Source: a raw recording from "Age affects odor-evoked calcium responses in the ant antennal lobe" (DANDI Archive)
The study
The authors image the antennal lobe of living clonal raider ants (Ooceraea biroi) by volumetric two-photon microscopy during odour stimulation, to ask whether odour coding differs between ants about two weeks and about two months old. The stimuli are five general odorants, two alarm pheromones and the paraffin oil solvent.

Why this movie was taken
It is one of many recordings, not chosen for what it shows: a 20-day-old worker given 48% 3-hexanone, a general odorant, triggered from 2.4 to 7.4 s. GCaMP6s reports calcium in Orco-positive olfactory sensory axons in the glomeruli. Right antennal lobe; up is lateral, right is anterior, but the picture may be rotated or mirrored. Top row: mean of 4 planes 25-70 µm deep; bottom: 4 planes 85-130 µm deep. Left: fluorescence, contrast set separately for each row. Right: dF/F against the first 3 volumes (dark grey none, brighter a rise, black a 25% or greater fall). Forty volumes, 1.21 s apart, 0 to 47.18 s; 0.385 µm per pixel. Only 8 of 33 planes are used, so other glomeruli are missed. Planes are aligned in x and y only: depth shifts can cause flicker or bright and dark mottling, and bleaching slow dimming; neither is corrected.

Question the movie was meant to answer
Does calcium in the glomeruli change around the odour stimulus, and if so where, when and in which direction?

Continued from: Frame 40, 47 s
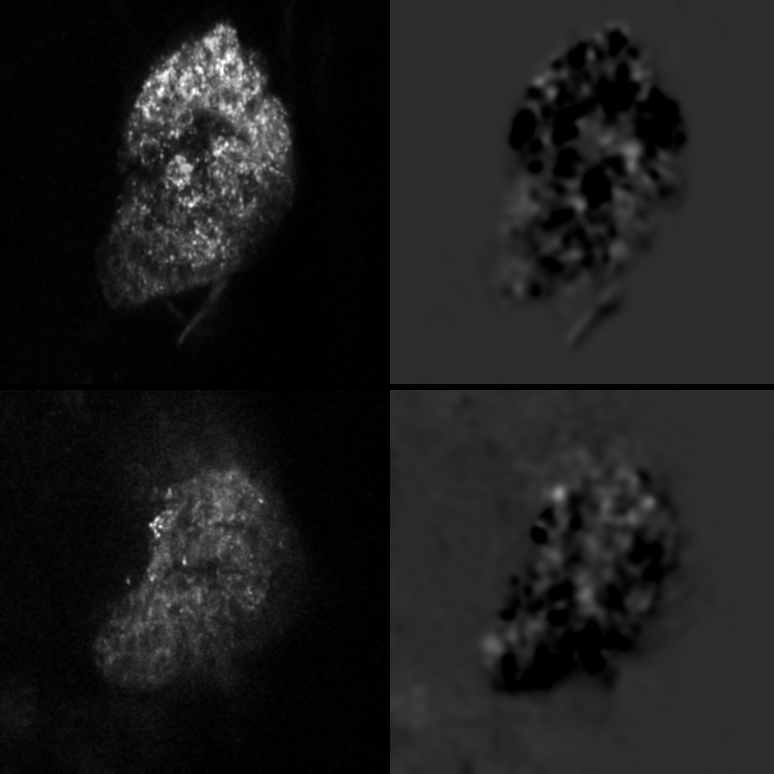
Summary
In the ant antennal lobe, Orco-positive sensory axons carry odour signals from the antenna into glomeruli. Spikes reaching their terminals admit calcium, which brightens GCaMP6s. The terminals were at rest at 0 s and showed no glomerular rise until 4.8 s, when deep anterolateral and medial patches lit up, with weaker posteromedial and central ones. More joined by 6-7 s. By 8 s most of the deep neuropil was raised, while the shallow lobe rose only in its medial part, above and beside the medial glomerulus. The response peaked near 10 s, after the trigger ended at 7.4 s, with deep fluorescence on average more than doubled. It then declined gradually and unevenly at both depths: the medial glomerulus neared baseline by 25 s, while anterolateral, central and small posteromedial patches remained at 31 s. A brief lurch at 17 s, mainly in the shallow planes, and smaller shifts at 28, 35, 40 and 45-47 s disturbed the decline. By 47 s only weak gains remained among broad losses, which bleaching and displacement could explain.

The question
The movie answers most of it. Calcium rises around the odour in many deep glomeruli and in the medial shallow lobe: from 4.8 s, strongest near 10 s, then falling over tens of seconds. Comparing 0 with 8 s shows it best, because the medial glomerulus becomes a sharp round body in deep raw fluorescence and brightens in the shallow planes. The frames at 19, 31 and 47 s show the decline. Another 3-hexanone recording from this ant, and recordings from two other ants, show broad deep rises from the same volume. An alarm pheromone in this ant and propionic acid in another ant give no such broad rise, so neither movement nor the trigger alone is a likely cause. The number of glomeruli is uncertain, since blur and depth shifts may merge neighbours and most of the lobe's planes are not shown. No decrease is secure evidence of inhibition. No solvent control was compared.

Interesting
1. Calcium in the sensory terminals outlasts the trigger by tens of seconds. Receptors may keep firing, odour may linger, or calcium may clear slowly. I am fairly confident to about 31 s, because the deep planes barely moved in the lurch, the shallow medial signal fades in parallel, and other 3-hexanone recordings also stay raised. Later values are less secure. Measuring odour at the antenna with a photoionization detector, recording sensilla and adding a structural fluorophore would separate these.

2. Glomeruli differ in time course: the medial one slows by 8 s and falls to half its peak by about 16 s, the anterolateral one by about 20 s and the small posteromedial one by about 23 s. Receptor affinity, adaptation or presynaptic inhibition could differ. My confidence is moderate, since small depth shifts could alter each course. Repeated trials across doses, with and without GABA-receptor blockers, would test this.

3. One shallow glomerulus is bright at rest yet shows no rise, here or in the other 3-hexanone recording from this ant. It may have dense terminals, high GCaMP expression or tonic input. I am confident of its brightness and fairly confident of its silence to this odour. Antennal nerve section, a structural marker and a wider odour panel would distinguish these.

